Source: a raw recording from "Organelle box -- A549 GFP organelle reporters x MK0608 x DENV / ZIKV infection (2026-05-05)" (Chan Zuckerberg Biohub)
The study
Live A549 human lung adenocarcinoma cells, each well with one GFP organelle marker and one mCherry virus reporter, are filmed with or without dengue or Zika virus, and with MK-0608 (an inhibitor of viral genome replication) or its solvent DMSO.

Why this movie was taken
It is one of 16 fields of the uninfected, drug-treated well (MK-0608, 30 µM), a control for the drug alone; the other wells with this marker are uninfected with DMSO and Zika-infected with DMSO. Top left: GFP-TOMM20, mitochondrial outer membrane (maximum projection, possibly not the cells' whole depth). Top right: label-free phase, one plane. Bottom left: mCherry pAL17, a Zika translocation sensor; from general knowledge, such sensors are anchored in the endoplasmic reticulum and enter the nucleus once cut by the viral protease. Bottom right: merge, GFP green, mCherry magenta. Spinning-disk confocal, 0.353 µm per pixel; 4 frames at 0, 6, 12 and 18 h after the first frame. Fixed contrast, gamma 0.7; the brightest parts can saturate. No correction for bleaching, drift or focus. Cells can move, divide or detach unseen between frames. Nobody chose this field for what it shows.

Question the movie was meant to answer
In uninfected cells given MK-0608, do the mitochondria, the sensor's distribution and the cells' number and shape change over 18 h, and if so how?

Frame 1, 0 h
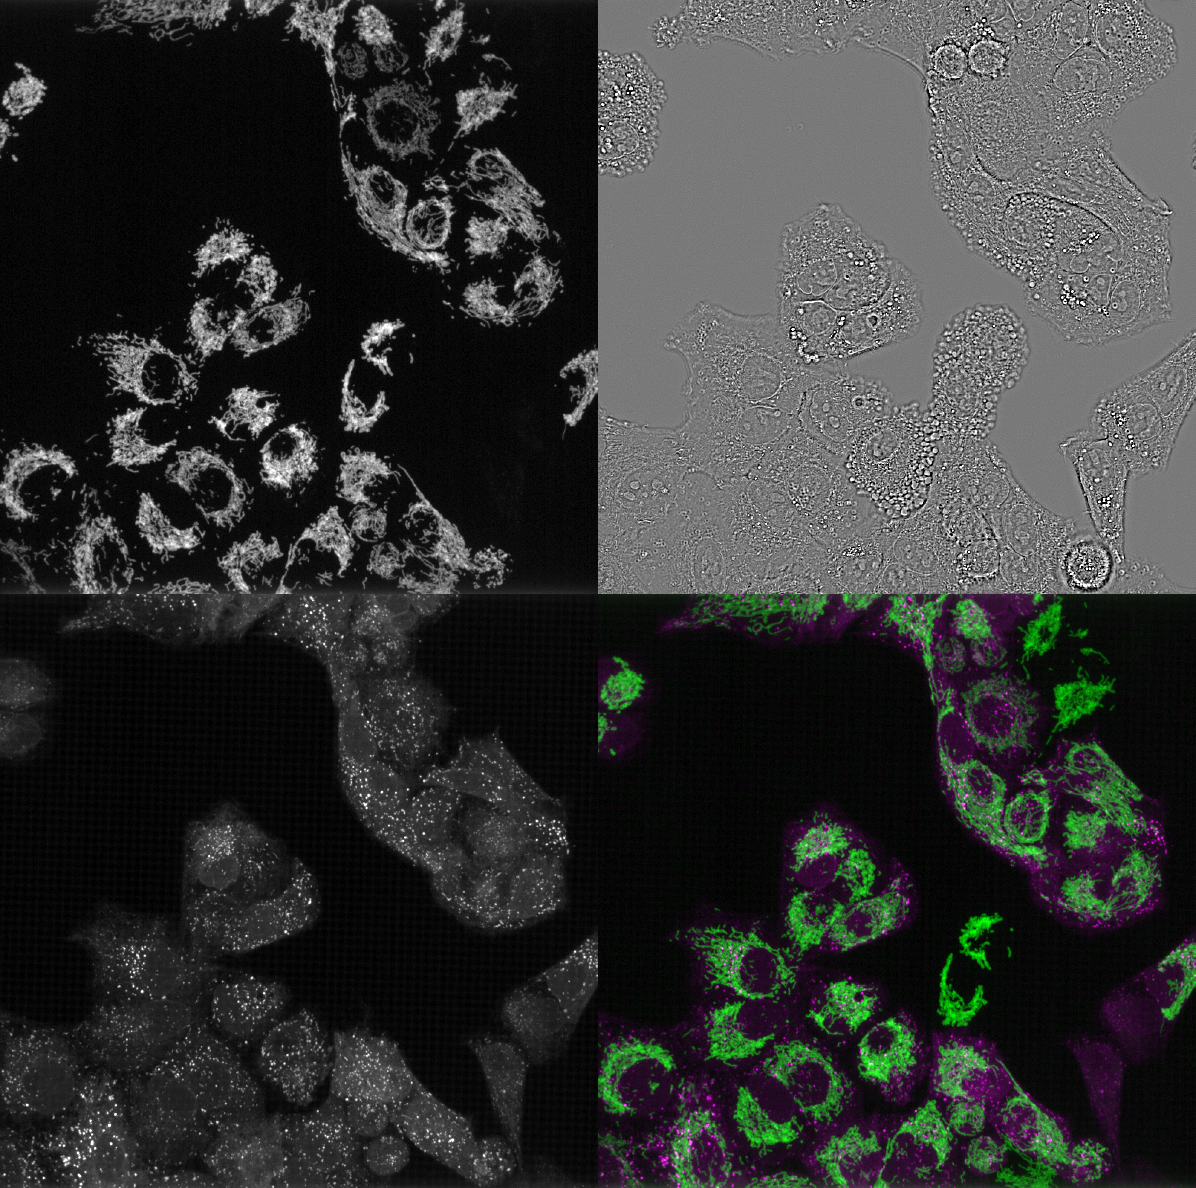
These A549 cells, an epithelial lung tumour line, grow as cohesive islands separated by bare substrate, which is about a third of the field. GFP-TOMM20, a receptor of the mitochondrial import machinery, outlines the organelles that normally fuse, divide and travel along microtubules. The sensor should stay anchored in the ER unless viral protease cuts it, so uninfected cells give its baseline. MK-0608 is a nucleoside analogue that, once phosphorylated, stops viral RNA synthesis. With no virus here, the test is for side effects; mitochondria matter because their own RNA polymerase can accept some related 2'-C-methyl nucleotides (PMC3499576).

At the first frame most cells look healthy: they are well spread, and dense, thread-like mitochondria form perinuclear cages or one-sided crescents, with no widespread fragmentation. The sensor gives a diffuse signal plus many puncta, possibly aggregates or lysosomal mCherry. Some nuclei are as bright as their cytoplasm or slightly brighter, so nuclear signal alone would not prove cleavage. Reporter expression is a mosaic: two adjoining cells packed with refractile vesicles have bright TOMM20 but no measurable sensor, an equally vesicle-rich neighbour carries both reporters, and a spindle-shaped cell has sensor but almost no TOMM20. Two adjoining round cells may be newly divided daughters, and a lone round, refractile cell could be mitotic or dying. When the drug was added is not stated, so this may not be an untreated baseline.

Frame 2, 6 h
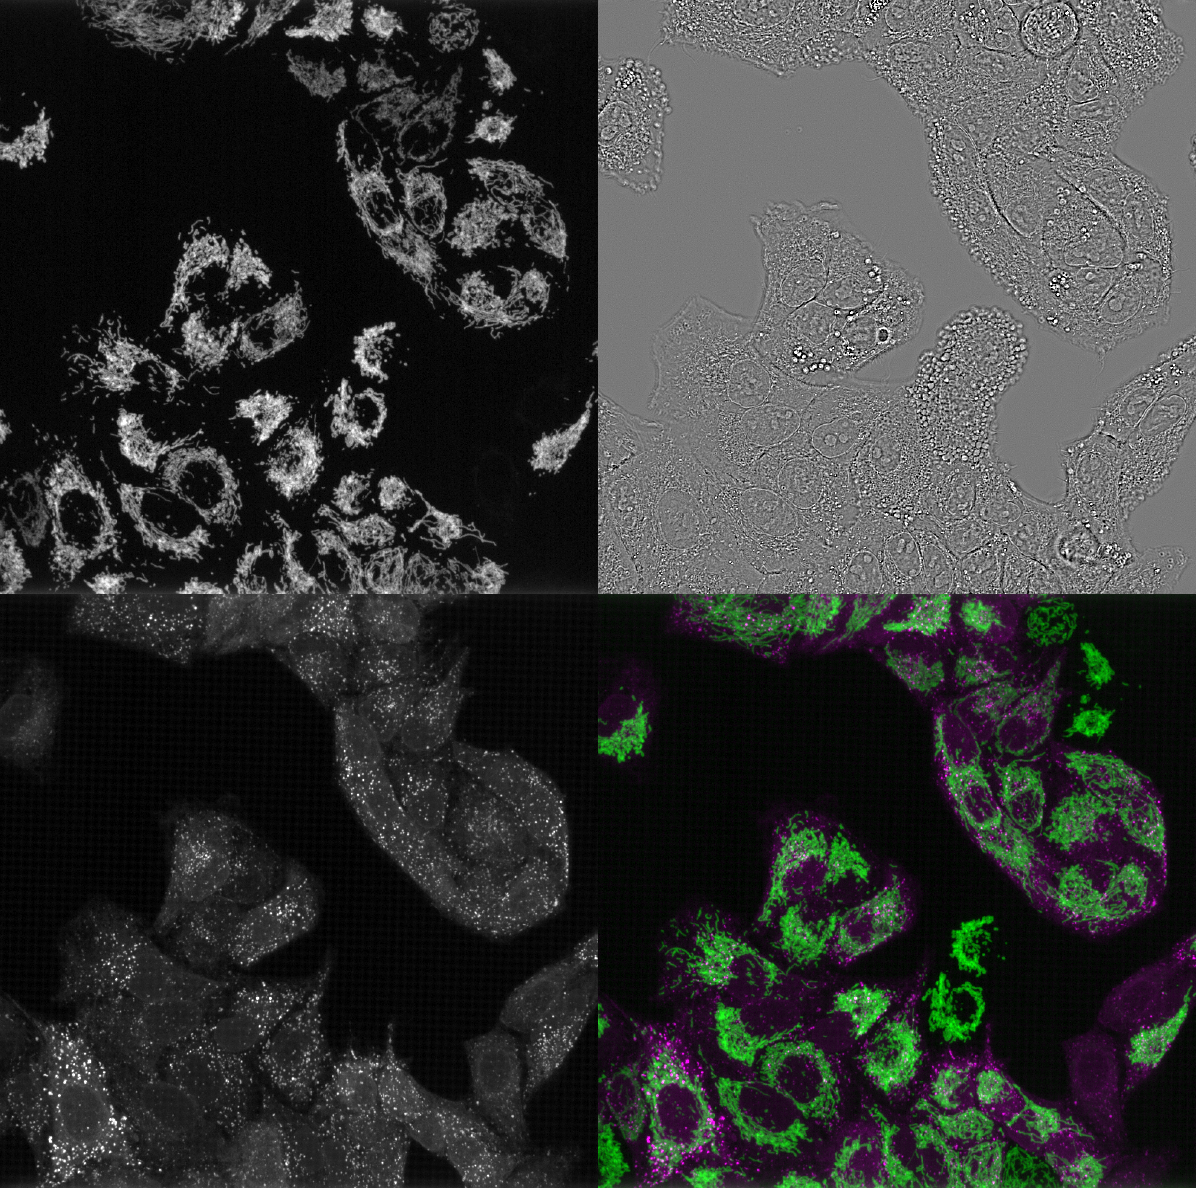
The cells are dividing, moving and remodelling, with no sign of collective toxicity after six hours. The two adjoining round cells in the upper island have flattened into the sheet, and their likely successors carry dim, spread mitochondria, which supports the earlier reading of new daughters. Several single cells appear to have given way to two smaller ones with the same reporter pattern: a large TOMM20-dim cell and a sensor-negative, TOMM20-bright cell in the upper island, and a sensor-bright cell at the margin of the lower one. Division is the likeliest reading, since the pattern is handed on. Another cell has rounded up with its mitochondria distributed through a sphere, probably entering mitosis. The lone refractile cell has lost its round outline, but its fate is unclear.

TOMM20-marked mitochondria remain mostly thread-like and dense around nuclei, so rearrangement, rather than network collapse, accompanies cell movement. The vesicle-rich, sensor-bearing cell has lost its beaded refractile border and flattened, while its sensor-negative neighbours stay granular, so this state is cell-specific and can be lost within hours. The spindle-shaped cell has broadened and now meets the sheet, and bare substrate has fallen to about 27% of the field.

The sensor shows no widespread shift into nuclei. One cell has strikingly large, bright puncta; similar puncta were there at 0 h, perhaps reflecting high expression or lysosomal accumulation.

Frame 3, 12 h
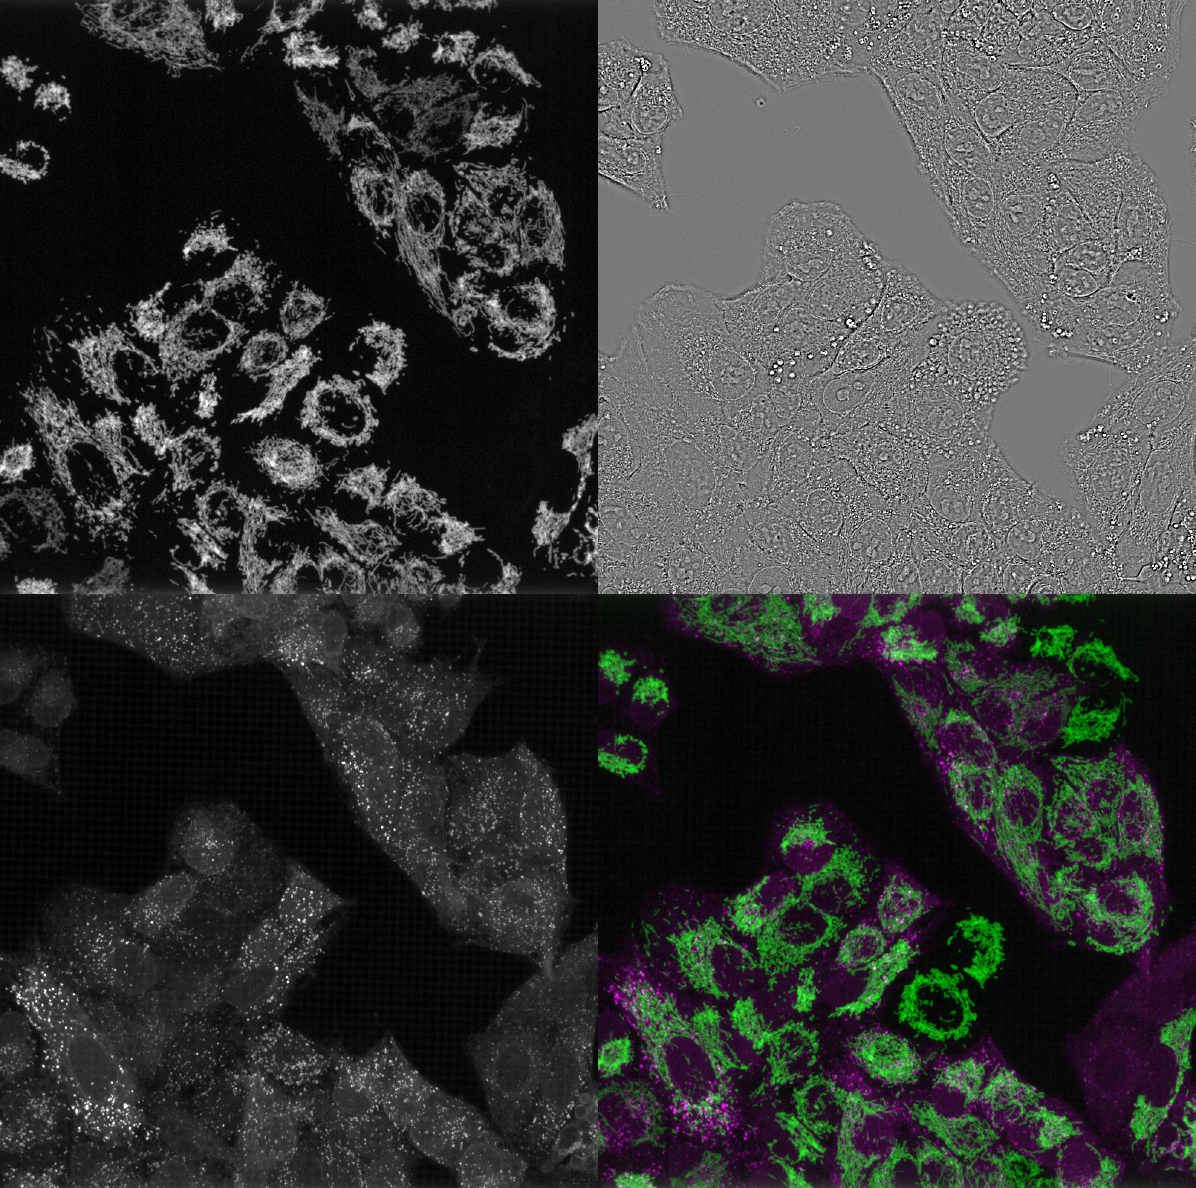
The sheet is still growing and spreading under MK-0608: the islands advance until bare substrate is only about a fifth of the field. The upper island now touches the group to its right, so a cell-free pocket is almost enclosed, open only through a channel a few micrometres wide beside the vesicle-rich cells. The cell that rounded up by 6 h is gone, and flattened cells occupy its place, consistent with completed mitosis. In the lower island, a puncta-rich, TOMM20-dim cell appears to have given way to two small neighbours with the same pattern, probably daughters. The left-edge group also gained cells, by division or entry; these cells have lost their beaded border and spread thin, filopodia-bearing edges.

Mitochondria follow each cell's shape. One upper-island cell has long threads aligned along its tapering body, while several lower-island cells carry shorter rods, perhaps from local fission; no network collapses. One of the two vesicle-rich, sensor-negative cells has smoothed and spread its mitochondria into a wide ring. At the lower-right edge, where the substrate was bare, a cell with looping mitochondria and sensor-rimmed vacuoles has moved in.

Sensor puncta in the brightest cell now cluster at both ends as it elongates. A few nuclei, especially at the left edge, reach about twice their cytoplasm, probably because the flattened cytoplasm there is thin; without virus this is baseline variation.

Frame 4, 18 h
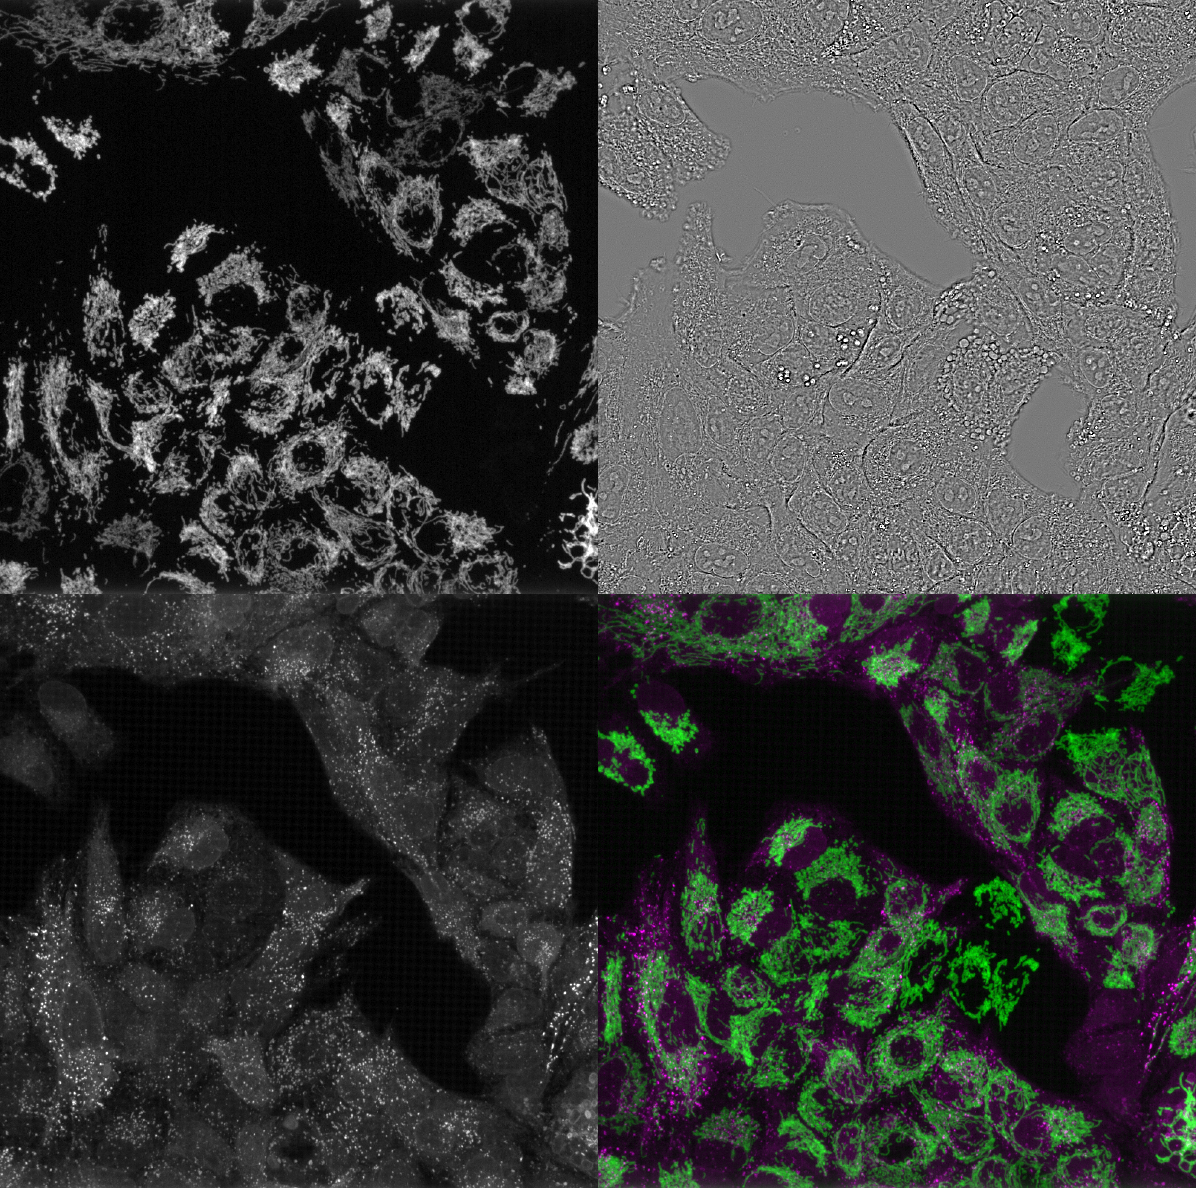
The islands are closing their gaps and becoming more crowded after 18 h in MK-0608, so the drug has not stopped growth or motility here. The upper and lower islands now join broadly, the pocket is sealed and has shrunk to about half its area, and left-edge cells have spread inward. Bare substrate is down to about 12% of the field. Where two vesicle-rich, sensor-negative cells stood, at least three now do, including a small adjoining pair that are probably daughters. In the crowded lower island one cell is probably in mitosis: no nuclear outline shows, and its mitochondria encircle a central patch that excludes the sensor, as condensed chromosomes would.

TOMM20 still marks threads in most cells, aligned lengthwise where cells elongate at the lower-left margin. Short rods persist in the vesicle-rich cells and left-edge group, whose border is beaded again after being smooth at 12 h, so this state can return as well as fade. The vacuolated cell at the lower-right edge has come further into view, with very bright, thick, looping mitochondria around vacuoles; it could be stressed or overexpressing TOMM20.

The sensor remains diffuse and punctate, with no general nuclear shift. The brightest cell's puncta are strung along its length and somewhat dimmer, through bleaching or turnover. Similar granular cells occur in uninfected DMSO fields, so granularity need not reflect the drug.

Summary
A549 cells grow as cohesive epithelial islands that spread by crawling and dividing, and their mitochondria rearrange along with cell shape. At 0 h bare substrate covered about a third of the field, most cells had dense, thread-like perinuclear mitochondria marked by TOMM20, and the sensor was diffuse and punctate. By 6 h two adjoining round cells had flattened into the upper island, several single cells had been replaced by pairs with the same reporter pattern, and another cell had rounded, probably for mitosis. By 12 h flattened cells occupied its place, and the advancing islands had almost enclosed a cell-free pocket. By 18 h the islands joined broadly, the sealed pocket had halved, bare substrate was about 12%, and one cell was probably in mitosis. Mitochondria lengthened along elongated cells, while vesicle-rich cells and the left-edge group carried shorter rods. One edge cell had thick, looping mitochondria. No general network collapse or shift of sensor into nuclei appeared, as expected without viral protease, and no wave of rounding or detachment was seen.

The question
Largely answered for gross effects. Under MK-0608, visible nuclei rise from roughly 50 to 75 by an approximate hand count, mainly through probable divisions, though some cells entered the field. Bare area falls from 33 to 12%; in two uninfected DMSO fields it falls from 50 to 24% and 41 to 23%, so spreading is comparable. Cells flatten, crowd and in places elongate. Mitochondria stay mostly thread-like in all four frames, and a rough measure of their length shows no progressive shortening here or in a second drug-treated field. The sensor keeps its diffuse and punctate pattern; a few nuclei reach about twice their surroundings without progressive accumulation, whereas cleaved sensor in a Zika-infected field fills selected nuclei at roughly two to five times theirs. Puncta fade slightly with or without drug. The movie therefore argues against gross toxicity, but cannot exclude slower growth, altered respiration or mild fragmentation. Those need tracked counts across all fields and a respiration or mitochondrial protein assay.

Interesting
First, two vesicle-rich cells have bright TOMM20 but sensor at background level, and at least three such cells stand there at 18 h. The traits are separable: another vesicle-rich cell carries sensor, and sensor-negative cells in the upper island are less vesicle-packed. Reporter loss is probably inherited within clones, while the vesicle-rich state comes and goes, as the left-edge group shows by smoothing at 12 h and beading again at 18 h. Similar cells occur with DMSO. Lipid storage or lamellar bodies are guesses, since A549 cells resemble alveolar type II cells. Lineage tracking with lipid-droplet, lysosome and surfactant-protein stains would test it.

Second, the lower-right cell has looping mitochondria around sensor-rimmed vacuoles at 12 h, very bright and thick by 18 h. The rims suggest ER wrapped around the vacuoles or swollen into them. Stress, or clumping from high TOMM20 expression, could explain it; confidence is low with one cell. No similar cell was noticed in two DMSO fields. Membrane-potential dyes and its frequency across all fields would help.

Third, the brightest sensor cell keeps large puncta as it elongates from 6 to 18 h, though they dim. Acid-resistant mCherry may be collecting in lysosomes after ER turnover. The puncta are clear, their identity a guess; LysoTracker, an ER marker and blocked autophagy could distinguish lysosomes from aggregates.

